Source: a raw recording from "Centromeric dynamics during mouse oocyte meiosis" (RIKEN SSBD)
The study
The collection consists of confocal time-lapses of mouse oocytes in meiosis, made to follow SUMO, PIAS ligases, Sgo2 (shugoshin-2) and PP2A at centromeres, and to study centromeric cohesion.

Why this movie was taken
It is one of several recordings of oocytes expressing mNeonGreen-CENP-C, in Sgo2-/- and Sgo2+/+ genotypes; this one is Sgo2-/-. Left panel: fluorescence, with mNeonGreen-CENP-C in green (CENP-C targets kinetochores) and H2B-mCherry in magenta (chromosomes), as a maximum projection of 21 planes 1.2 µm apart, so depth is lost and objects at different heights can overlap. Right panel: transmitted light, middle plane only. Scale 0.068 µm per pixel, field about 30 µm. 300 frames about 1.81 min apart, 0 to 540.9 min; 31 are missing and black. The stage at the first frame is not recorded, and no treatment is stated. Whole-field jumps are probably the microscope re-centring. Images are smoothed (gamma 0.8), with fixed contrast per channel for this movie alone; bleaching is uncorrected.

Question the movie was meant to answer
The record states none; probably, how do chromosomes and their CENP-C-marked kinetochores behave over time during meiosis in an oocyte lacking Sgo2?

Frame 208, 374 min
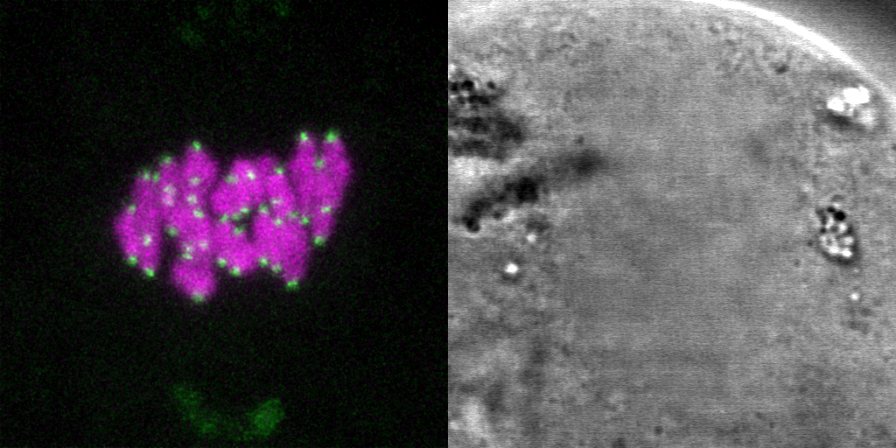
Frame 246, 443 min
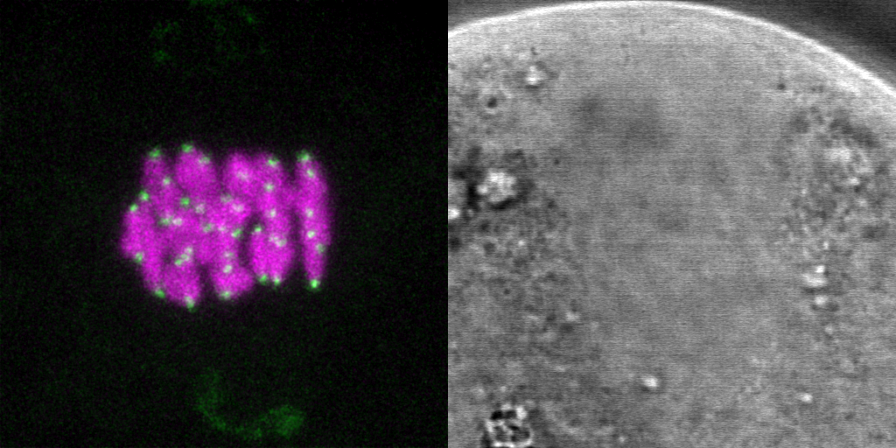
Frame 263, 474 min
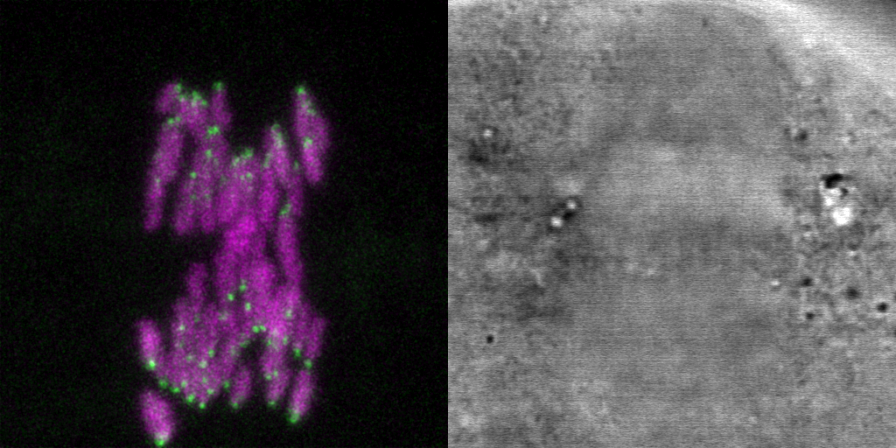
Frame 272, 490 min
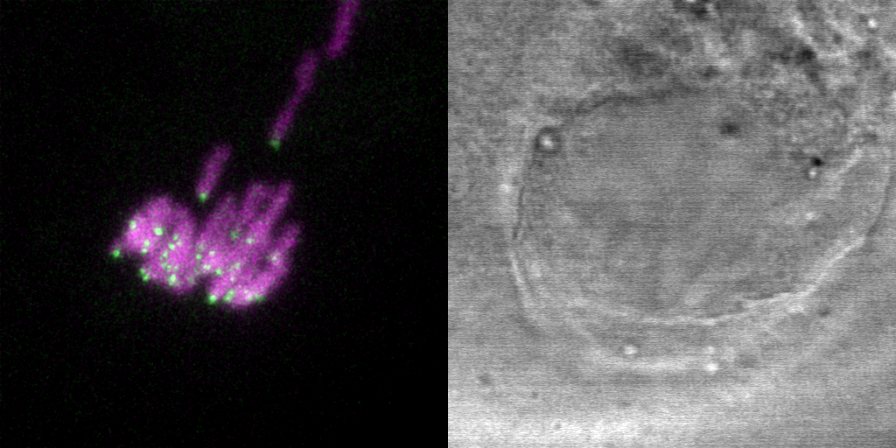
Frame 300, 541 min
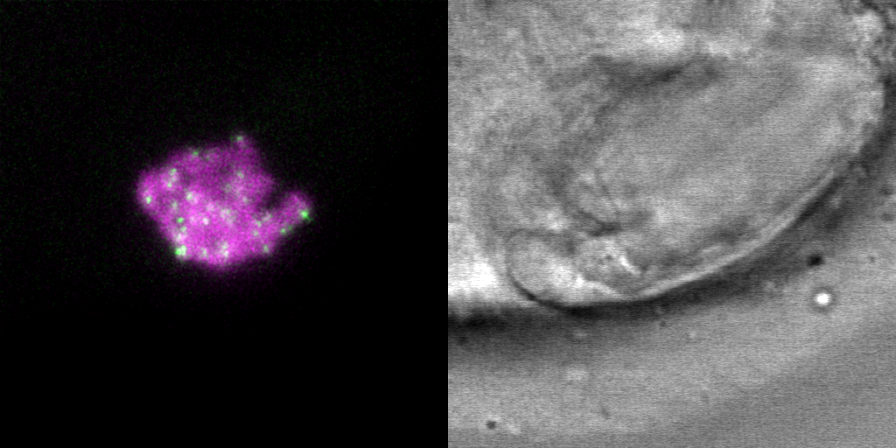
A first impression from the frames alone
Sister CENP-C pairs disperse within minutes of homolog separation, yet sisters still appear to travel to the same pole. Seen: at 467 min about half of CENP-C foci sit in isolated pairs about 0.5 µm apart. By 472-474 min pairing is no more than expected for random placement, and later rods carry one terminal focus each. Foci still lead and arms trail toward the middle in both sets. Established: Sgo2-PP2A protects centromeric Rec8 at anaphase I, and fixed oocytes without Sgo2 lose it (PMC8629431). Inference: the link seems lost during early anaphase movement, not before it, and unlinked sisters may still follow microtubules to one pole, so co-segregation would not need cohesion once attachments are set. Loss of protection itself is expected; the delay of a few minutes and the shared destination deserve measurement.

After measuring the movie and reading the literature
Sister chromatids fall apart in anaphase without Sgo2
In three of three filmed mouse eggs lacking the protector Sgo2, sister kinetochores lost most or all of their pairing within minutes of the paired chromosomes separating, while about equal numbers went to each side, as earlier papers already say happens.

What could not be tested comes first: there is no cohesin or microtubule marker, depth is lost, frame 261 is missing, and only a minority of kinetochore pairs could be followed beyond early anaphase. Cause and the fate of every pair are therefore inferred.

In meiosis I homologs separate while sister chromatids stay joined near their centromeres, where Sgo2 protects cohesin from separase. In this Sgo2-/- oocyte the reader saw paired CENP-C dots lose their pairing in anaphase I yet seem to share a pole, and suggested that the link fails a few minutes into the movement.

The loss of pairing is real. At 467 min 66% of foci are mutual neighbours within 0.75 µm against 34% for shuffled positions; pooled from 476 min it is 30% against 32%, at chance for all three detection thresholds. It repeats in both other Sgo2-/- oocytes that divide, 3 of 3 in all, and is absent in 2 of 2 Sgo2+/+ oocytes (z 14.7 and 10.4). One result goes against a clean statement: oocyte 160922_L6 falls to chance, then shows a modest excess (43% against 31%, z 5.9), so some sisters may stay close or crowding may bring foci together. FigS3E_L5 also keeps a slight excess at the loosest threshold.

Projection could hide pairs or create false ones, but would do so in both genotypes, and foci rise to about 80, the number expected, as pairing falls. The movies were shown smoothed with fixed contrast; neither would separate dots in one genotype only.

The delay cannot be decided. Spacing rises in the first one or two frames of homolog motion in 3 of 3 knockouts, which suggests no long lag; but one Sgo2+/+ oocyte also loosens then, and a stricter threshold is too noisy. Spacing cannot date cohesin cleavage, because unlinked sisters pulled to one pole remain close.

The shared destination is supported. None of 54 early isolated pairs in three knockouts straddles the homolog gap, and the few that can be followed drift from about 0.4-0.6 µm to 0.9-1.9 µm; linking was done within each side, so it cannot itself prove this. Counts in the main oocyte are 35/36, then 41/40. Late rods have one leading focus and trailing arms.

Both points are in print. PMC5612927 says that without Sgo2 chromosomes segregate correctly in meiosis I and sisters then fall apart in anaphase I; PMC8629431 shows all Rec8 vanishing at anaphase I onset and co-orientation persisting without centromeric Rec8 in bivalents. The source paper was not available. What is left as new is at most the live time course in three oocytes.

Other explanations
1) Sisters stay paired but are hidden by projection or poor resolution. Against: resolved foci rise to about 80 as pairing falls; Sgo2+/+ in the same projection resolves up to 75 and stays paired. For: other3 keeps a weak pairing excess at frames 321-327 (z 5.9), which could be crowding, chance alignment or some sisters still together. About 3% as the whole explanation.

2) A real delay of minutes between homolog separation and sister unlinking (the reader's inference). For: full dispersal takes roughly 2-11 min. Against: spacing rises within 1-2 frames in 3 of 3 knockouts at k=5, and drift apart takes time even after instant cleavage. Weakened by widening in Sgo2+/+ L8 and noise at k=6. About 10%; cannot be decided here.

3) Sisters already unlinked before anaphase but held by arm cohesion. Pre-anaphase spacing is 0.39-0.43 µm in knockouts and 0.36-0.42 in Sgo2+/+: no sign of it, not excluded. About 7%.

4) Sisters going to opposite poles. Against: 0 of 54 early pairs straddle the gap, and counts of 41/40. A few swaps cannot be excluded, because pairs were defined by closeness and most links are lost later. About 3% for more than an occasional pair.

5) Ordinary anaphase spreading. Against: 2 of 2 Sgo2+/+ stay paired (z 14.7, 10.4), though both loosen.

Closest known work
Nearest: PMC5612927 (opened by passages). It states that without Sgo2 bivalents are correctly oriented and segregate in meiosis I 'but then sister chromatids fall apart in anaphase I', because kinetochore pairs are still attached monopolarly, citing the knockout paper. Same: both halves of the finding. Differs: a summary of earlier work, with no live kinetochore time course in the passages read.

PMC8629431 (opened). Arm, centromeric and pericentromeric REC8 disappear simultaneously at anaphase I onset in Sgol2-/- oocytes (Figure 4C). Cutting centromeric REC8 in bivalents widens sisters from 0.39 to 0.71 µm, yet co-orientation persists while chiasmata hold the homologs. Live imaging (Video S7) shows chromosomes without centromeric cohesin becoming single chromatids after meiosis I. Same: timing at the molecule and cohesion-independent co-orientation. Differs: the Sgol2-/- REC8 data are super-resolution immunostaining; the live case uses TEV cleavage.

Left as new: at most a live Sgo2-/- time course of sister spacing. PMC12436617, PMC7617652, PMC12618256: abstracts only, not opened.

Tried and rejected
Stating that sisters part at exactly the homolog-onset frame: withdrawn, because Sgo2+/+ L8 widens too and k=6 is noisy. Calling dispersal complete in all knockouts: withdrawn, because 160922_L6 shows excess pairing at frames 321-327 at all three thresholds and FigS3E_L5 at k=4. A preferred direction of parting: none clear at late stages. Isolated-pair criterion alone: noisy (z -1.3 at frame 262, 1.9 at 263). Threshold 4: too many foci (up to 112 where 80 are expected). The axial measure fails in the tilted L8. A first pooled run returned nothing and was repeated as checks.

